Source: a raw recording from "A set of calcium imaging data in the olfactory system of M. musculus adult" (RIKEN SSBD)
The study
In vivo two-photon GCaMP imaging of sensory neurons, their axon terminals in glomeruli, and mitral/tufted cells in adult mice. The experiments compare activity during nasal airflow and during odors at several dilutions.

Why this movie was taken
It is one trial of a concentration series that also has a blank and valeraldehyde-mixture trials. The mouse is tracheotomized, with artificial sniffing, one cycle per 0.6 s (inferred). GCaMP3 reports calcium in mitral/tufted cells (dendrites in glomeruli, inferred). Odor: mixture containing benzaldehyde, 1:300 (from the file label; proportions unknown). Stimulus times are not recorded; onset at about 55 s is inferred from sampled trials of the series, offset is unknown. Both panels show the same 509 x 24 µm strip, 0.66 µm per pixel. Top: fluorescence, lightly smoothed. Bottom: dF/F against the mean of 48-53 s, 4 µm blur: black no change, red +30%, yellow +80%, white +150% or more, blue -25%, cyan -50%. 207 frames, 0.106 s apart, each the mean of 3 scans, cover 48.0-69.8 s of 73 s. No motion or bleaching correction, so movement or drift can mimic change.

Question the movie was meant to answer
Does fluorescence along the strip change during the trial, and if so where, when and in which direction?

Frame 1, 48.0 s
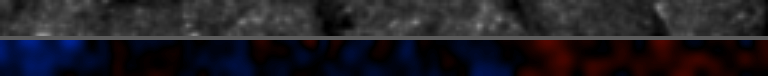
Mitral and tufted cells, the output neurons of the olfactory bulb, are shown here before the inferred odor onset, probably by their dendritic tufts within several glomeruli. Patches of finely textured GCaMP3 fluorescence are separated by narrow dark gaps, which are probably glomerular borders, unlabelled periglomerular cells or vessels.

In each glomerulus, sensory axons expressing the same odorant receptor release glutamate onto these tufts. The resulting depolarization lets calcium in and brightens GCaMP3, while local interneurons can reduce release and firing, so a glomerulus may be excited or suppressed. Airflow alone can also drive sensory neurons, so with artificial sniffs about every 0.6 s the resting state need not be silent. The benzaldehyde-containing mixture will test which glomeruli add to, or drop below, that activity.

Calcium is now near its pre-odor mean. Tufts at one end of the strip sit modestly below it and those toward the other end slightly above, with no glomerulus strongly active. That split might reflect ongoing or sniff-linked activity that differs between glomeruli, but one frame cannot separate this from noise, drift or slight tissue movement. Later changes should outlast a sniff and respect glomerular borders to count as odor responses.

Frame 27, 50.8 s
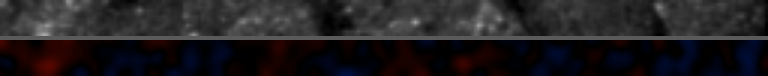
The mitral and tufted cells are already following the artificial sniffs, so their resting state is a rhythm rather than silence. Calcium in tufts at the first end rises and falls by about 10% roughly every 0.6 s, peaking near 48.2, 49.5, 50.0 and 50.6 s, with a weaker pulse near 48.9 s. The small territory next to them, the central glomerulus and the far end swing in nearly the same phase by about 4-5%. The bright glomerulus before the broad dark gap barely swings. The dim glomerulus moves by only about 2%, nearly opposite, and is slightly high near 49.2, 49.7 and 50.4 s when its neighbours are low.

Airflow probably supplies this drive, either by pressing on sensory neurons or by carrying traces of odor. In other mice, some superficial tufted cells respond to inhaled clean air (PMC6597857). Tissue movement is a weaker explanation, because glomeruli differ in strength and phase and their fine structures do not shift sideways with the rhythm, though movement in depth is harder to exclude. No glomerulus has entered a sustained state. These sniff-sized swings, about 10% at the first end and 5% or less elsewhere, are what an odor response must exceed.

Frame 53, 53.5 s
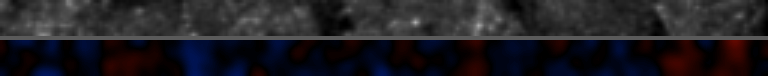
The mitral and tufted cells keep pulsing with each artificial sniff at unchanged strength, and no glomerulus has left this rhythm. First-end tufts peak near 51.2, 51.8, 52.4 and 53.0 s at about 6-8% above their mean and dip by about 6-8% in between. The small territory, central glomerulus and far end follow at about half that size. The dim glomerulus again swings only weakly and nearly opposite to the first end, so it is slightly low at 53.0 s. All are near baseline by 53.5 s, between two sniffs.

Differences in strength and phase stop at glomerular borders, including the oblique edge of the central glomerulus. This suggests that each glomerulus receives its own share of airflow-driven input, set by how its sensory neurons respond to airflow and perhaps by local interneurons. A single movement of the whole strip would not easily produce opposed swings in neighbouring territories. The regular rhythm, repeated on every sniff, makes sniff locking more secure, although the sniff times themselves were not recorded. Without any lasting rise or fall, the odor has probably not yet arrived.

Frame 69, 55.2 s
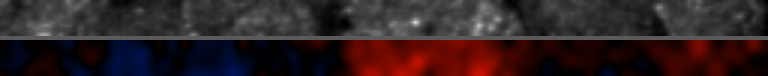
The central glomerulus has begun a calcium rise that is probably the first odor response. Between 55.1 and 55.2 s its tufts went from the low point of their sniff swing, about 3% below their mean, to about 15% above it, almost throughout the territory between the broad dark gap and the oblique border. Sensory axons there probably recognise a mixture component and release glutamate onto tufts that share this input, so they rise together. The step fits the inferred onset near 55 s. Bright spots stayed in place while the neighbour across the gap remained at or slightly below its mean, which argues against movement of the whole strip. One frame cannot yet show that it outlasts a sniff.

Far-end tufts rose to about 7%, and the dim glomerulus stayed near its mean; neither clearly exceeds earlier swings. Until then the airflow rhythm had continued, with first-end peaks near 53.6, 54.2 and 54.9 s and the same timing in the small territory. No suppression is established.

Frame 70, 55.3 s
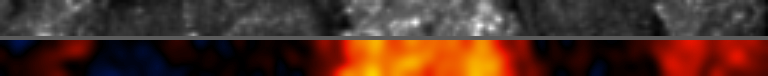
The mitral and tufted cells of the central glomerulus are now strongly excited, and a second glomerulus at the far end is joining more weakly. In about 0.1 s the central tufts climbed from about 15% to about 50-55% above their mean, well beyond any pre-odor swing, which makes an odor response much more likely. So steep a rise across the whole territory probably reflects a synchronous volley from sensory axons, with calcium entering as the tufts depolarize and fire. GCaMP3 reports with a lag, so the input probably began slightly earlier.

The far-end tufts reached about 20%, so their weak rise at 55.2 s was probably the start of a response too. The dim glomerulus between them stayed near baseline, and so, until now, did the neighbour across the broad gap. This selectivity fits differing receptor inputs and argues against movement or a general rise in airflow drive. Whether the response persists beyond one sniff remains open.

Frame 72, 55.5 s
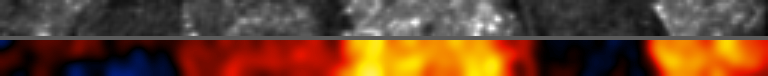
The odor response is spreading to more glomeruli in sequence. Tufts in the neighbour across the broad gap, flat at 55.3 s, began rising at 55.4 s and are now about 20% above their mean. Calcium rises across its whole width and stops at its far border, which favours its own input over light scattered from the central glomerulus. Meanwhile the far-end tufts have climbed from about 20% to about 55%, while the central ones have levelled off for now near 65-70%.

This staggering probably reflects receptors of differing sensitivity: weaker input brings tufts to threshold later as odor builds up within the sniff. Slower receptor activation, or local inhibition, could also delay some.

The dim glomerulus and the small territory beyond the late responder remain at or slightly below their means. Inhibition from active neighbours could do this, but the dips are no larger than pre-odor swings.

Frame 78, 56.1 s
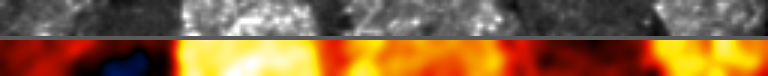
The late-responding glomerulus across the broad gap has become the most strongly excited, and two weaker responders are just appearing. The late responder's tufts climbed from about 20% above their mean at 55.5 s to about 105-115% by 56.0 s, steepest from 55.6 to 55.9 s, then levelled off. This weakens my idea that late onset meant weaker input. Slower receptor activation or early inhibition could delay a strong response, and baseline brightness also affects dF/F.

Central tufts rose again to their highest level, about 80%, near 55.8 s, then eased to about 60%, while the far end held near 62% and climbed to about 76% at 56.1 s. Both responses have now outlasted one sniff, probably through renewed input, though slow GCaMP3 decay helps bridge sniffs.

At 56.1 s the first end jumps to about 17% and the dim glomerulus to about 12%, both beyond their pre-odor swings, so odor drive is probably reaching them too. The small territory does the reverse: it has stayed nearly flat, missing the rise expected with the 55.4 s sniff, so its airflow-driven input or its tufts may be held down.

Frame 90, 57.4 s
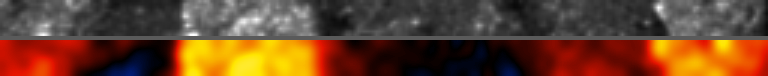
The central glomerulus has lost its response while others stay excited. Its mitral and tufted cell tufts peaked again near 68% above their mean at 56.4 s, fell to about 20% by 56.8 s, paused for one sniff, then reached baseline by 57.4 s. Bright spots stayed in place, so calcium really fell. Odor removal alone would not easily explain this: the late responder is still about 70-90% and the far end about 55%. Receptor adaptation or inhibition from periglomerular and granule cells may have ended the drive, with GCaMP3 decay smoothing the fall.

Late-responder calcium peaked near 130% at 56.5 s, dipped at 56.8 s, recovered to about 115% by 57.1 s, and fell again, suggesting renewed input with each sniff. The first end swings between about 10% and 32%, and the dim glomerulus pulses to about 16%, both peaking near 56.3, 56.9 and 57.4 s. First-end pulses are three times their pre-odor size and arrive about 0.25 s later in the sniff cycle, so odor input has probably replaced the airflow rhythm there. The small territory has nearly lost its rhythm and part of it stays 3-4% low, making weak suppression more plausible.

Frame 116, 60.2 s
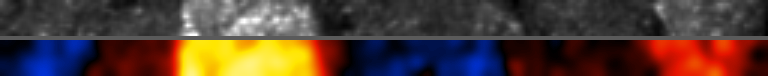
The responding glomeruli have separated into distinct time courses, so the mitral and tufted cells keep reporting the odor after their initial pattern has broken up. Late-responder tufts pulse with every sniff between about 55-70% and 90-110%, peaks shrinking only slowly, which requires renewed input rather than slow GCaMP3 decay. Far-end tufts decline steadily from about 55% to below 30%, perhaps through receptor adaptation. Dim-glomerulus tufts keep pulsing weakly, to about 10%.

Central tufts sank below baseline, to about -6 to -8% from 59.2 s, and almost stopped following the sniffs. This dip fills the territory, stops at the oblique border and outlasts several sniffs, so suppression after excitation is now likely. It is about as deep as the troughs of their earlier swings, as if airflow-driven activity had been removed. Adapted axons could cause this, or interneuron inhibition; in other mice, suppressed mitral and tufted cell calcium usually accompanies less glutamate input (PMC8059884).

First-end pulses shrank with each sniff, and by 60.2 s the tufts were near -10%. The small territory's rhythm has returned since about 58.9 s, peaking near 10% by 60.2 s, so its loss was probably a transient suppression.

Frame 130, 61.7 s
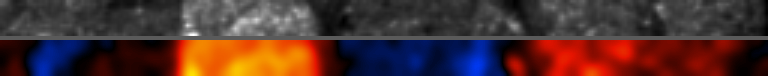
The dim glomerulus, pulsing weakly until now, is receiving stronger drive on each sniff. Its mitral and tufted cell tufts peaked about 12% above their mean at 60.4 s, 16% at 61.1 s and 24% at 61.7 s, falling back between them. The 0.6 s spacing and the rise across the territory suggest sniff-driven input that is strengthening, perhaps through slow receptor activation or fading inhibition. The small territory's pulses grow too, to about 16% at 61.3 s, in the same phase as its pre-odor rhythm.

Late-responder tufts swing between about 50-55% and 90%, peaking near 60.1, 60.7 and 61.3 s, when the dim glomerulus is low. The two glomeruli therefore follow nearly opposite sniff phases, which argues against movement in depth shared by the strip.

Central tufts stay near -8 to -9% with almost no sniff rhythm, strengthening the case for suppression. First-end pulses have become small and ride below baseline. Far-end tufts held near 25% until 61.3 s, then dropped to about 11% by 61.7 s. This quick fall could mean that the odor is leaving, or that their receptors have adapted further.

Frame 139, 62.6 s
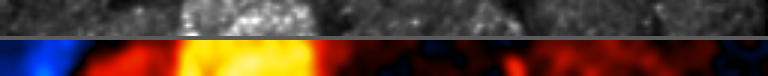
Several glomeruli change state together within about one second, as if the odor were being withdrawn. Central tufts, held at -9% with no rhythm until 62.2 s, rise to about 4-5% by 62.4-62.5 s, their first clear sniff pulse in about five seconds, so their suppression is probably lifting. Bright spots recover in place, so calcium really rose. Far-end tufts finish their drop, from about 14% at 61.9 s to 3% by 62.2 s. In other odor trials of this series, glomeruli also switch between about 61 and 63 s, which supports an odor offset here. An offset rebound or release from inhibition could then contribute to the rises.

The small territory gives its largest pulses so far, about 27% at 62.0 s and 23% at 62.6 s, with a return to 8% between. They coincide with the late responder's peaks near 85%, but scattered light is unlikely because the small territory stayed flat during that glomerulus's larger early response. Dim-glomerulus tufts peak at about 28% near 62.3 s, between them.

Part of the first end instead sinks to about -20% and stops pulsing, making its suppression more convincing.

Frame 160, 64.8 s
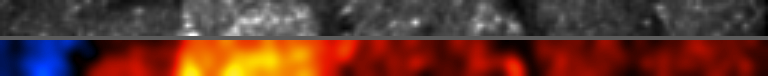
The late responder is slowly weakening, while the central glomerulus and far end are again pulsing with the sniffs. Late-responder tufts still rise on each sniff, but their peaks fall from about 88% above their mean at 63.1 s to 82%, 73% and about 68%, and their troughs from about 57% to 48%. Sniff-driven input probably continues at lower strength, through residual odor, adaptation or both.

Central tufts swing between about 4% and 15%, and far-end tufts between about 1% and 15%, peaking together near 63.0, 63.7, 64.2 and 64.8 s. These swings are near pre-odor size but come roughly 0.1-0.15 s earlier in the sniff cycle, so the return to airflow-driven activity is not complete. Dim-glomerulus tufts peak at about 23-28% some 0.2 s before them and half a cycle away from the late responder.

The first-end patch stays near -20% with no rhythm. Its fine texture dims in place while bright points beside it keep their positions, so lasting suppression is more likely than sideways displacement. A spot by the oblique border stays about 30% up, rising in place since about 60 s while central tufts were still low, so it may be a separately active dendrite.

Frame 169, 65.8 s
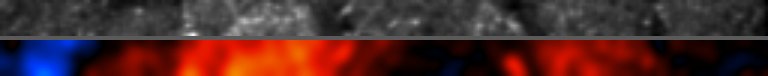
The late responder is losing drive but still follows the sniffs, so its mitral and tufted cells are declining in steps rather than simply decaying. Their calcium peaked near 68% above the mean at 64.9 s, fell to about 42%, recovered only to about 55% by 65.6 s, and is now about 37%. Each recovery requires fresh input, and its shrinking size fits receptor adaptation or falling odor concentration.

The order of glomeruli within each sniff holds for nearly two more cycles. Dim-glomerulus tufts reach about 20% at 65.1-65.2 and 65.8 s, just as central and far-end tufts return to near baseline and the late responder and small territory dip. In other mice, glutamate input from inhaled odor also reaches glomeruli with differing latencies and durations (PMC8059884); differing receptor timing or interneuron inhibition may do so here.

The first-end patch stays near -16 to -19% with only slight sniff modulation. Loss of both its mean level and its rhythm favours sustained suppression or withdrawn airflow drive over a shift of the tissue.

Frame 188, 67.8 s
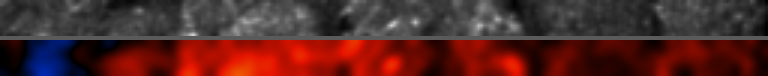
The late responder is winding down, while weaker sniff pulses persist around it. Late-responder tufts peak at about 52% above their mean at 66.2 s, 44% at 66.7 s, 36% at 67.4 s and about 30% by 67.9 s. The dim glomerulus keeps pulsing on every sniff, about 21% at 66.4 s, 18% at 67.0 s and 13% at 67.6 s, each time near a late-responder dip. Shared weakening favours falling odor concentration, but separate adaptation could do the same.

The small territory still alternates between about 8% and 24%, in the phase it had before the odor, and far-end tufts rise to about 8-12% on each sniff, so airflow-locked input probably continues. In the central glomerulus, pulses ride on a slowly rising level and reach about 17%. Its bright spots and a thin oblique process brighten more than the surrounding tufts without shifting, which could reflect a few active dendrites. The first-end patch has climbed from about -15% to about -9%, and faint sniff pulses reappear, so its suppression is probably beginning to lift.

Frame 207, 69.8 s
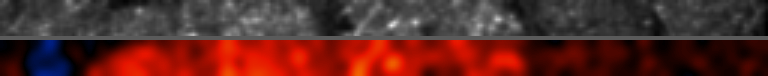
The mitral and tufted cells end the movie with a small remnant of the odor response on top of the sniff rhythm. Late-responder tufts level off at about 20-33% above their mean with weak sniff swings, so low residual drive and slow GCaMP3 decay probably both contribute. The small territory still pulses on every sniff, between about 6% and 23%.

The opposed phases survive at low amplitude: the dim glomerulus reaches about 13-16% near 68.2, 68.8 and 69.4 s, when far-end tufts are near baseline, and the reverse holds near 68.4, 69.1 and 69.6 s. Airflow alone could maintain this alternation.

Central tufts climb steadily from about 12% at 68.1 s to about 25% at 69.8 s, so they are probably regaining drive. Their spots and a thin oblique process stay highest but hold their positions, which suggests particular dendrites rather than displacement. The first-end patch recovers from about -13% at 68.1 s to slightly above its mean near 69.6 s, and its sniff pulses return with it. This joint recovery of level and rhythm in unchanged structures makes a lifted suppression more likely than drift.

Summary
Each glomerulus gathers sensory axons expressing one odorant receptor. They excite mitral and tufted cell dendrites, where GCaMP3 reports calcium, while interneurons can hold that output down. From 48 to 55.1 s, calcium pulsed with each 0.6 s artificial sniff, by about 10% at the first end and 5% or less elsewhere. Near 55.2 s the central glomerulus responded, reaching about 53% above its mean by 55.3 s and 80% at 55.8 s. Far-end tufts followed, then the late responder, which exceeded 100% by 56.0 s. The first end and dim glomerulus joined at 56.1 s with sniff-timed pulses, while the small territory lost its rhythm for about three seconds. Central tufts lost their response by 57.4 s and sat near -6 to -9%, almost without rhythm, from 59 to 62.2 s. Between about 61.3 and 62.6 s the far end dropped to near baseline, central pulses returned, and the dim and small territories pulsed most strongly, so the odor probably ended then. The late responder kept pulsing and weakened faster after 63 s, to about 25-30%. Receptor adaptation, local inhibition and changing odor concentration probably shaped these courses, but calcium alone cannot separate them.

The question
Yes, fluorescence changes, and in both directions. Large increases fill the central and far-end glomeruli at 55.3 s, compared with the 48.0 s resting state. By 57.4 s, the late responder and far end are high, the first end and dim glomerulus pulse more weakly, and central tufts are back at baseline. At 64.8 s the late responder still leads, and at 69.8 s a weaker rise spans the late responder, small territory and central glomerulus. Decreases are smaller but lasting: central tufts stayed below their mean until 62.2 s, and a first-end patch fell to about -20% around 62.5-64.8 s, then recovered. Fine structures stayed in place, so sideways displacement is unlikely, though slight movement in depth remains possible. In the blank trial of this series the sniff rhythm persists with steady timing, and slower changes stay within about 10% in every territory, so the large responses here are probably caused by odor. Stimulus times are unrecorded and each condition checked was one trial.

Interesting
1. Central tufts go from excitation to below baseline and stop following the sniffs while the late responder stays active. The dip is about as deep as the troughs of their earlier swings, so adapted axons may have lost airflow drive; interneuron inhibition could do the same. In other mice, suppressed calcium usually accompanies reduced glutamate input (PMC8059884). I am confident of the dip, not its cause. Imaging axon terminals and tufts together, with and without GABA receptor blockers, would help separate these.

2. Central, far-end, small and dim territories change together between about 61.3 and 62.6 s, and other odor trials of the series also switch between about 61 and 63 s. This probably marks odor offset, with release from suppression or rebound, but slow receptor activation could explain pulses that grow before it. I am moderately confident. Recorded valve times and varied odor durations would distinguish these.

3. Glomeruli pulse in a fixed order within each sniff. After 62.4 s the dim glomerulus leads, the central and far-end tufts follow about 0.2 s later, and the late responder comes about half a cycle after the dim one. The odor also moved first-end pulses about 0.25 s later in the cycle. Sniff phase may therefore carry odor as well as airflow information. I am confident of the rhythm, which the blank shares, but less so of its meaning, because sniff timing is inferred. Recorded airflow, altered sniff rates and repeated trials would test it.

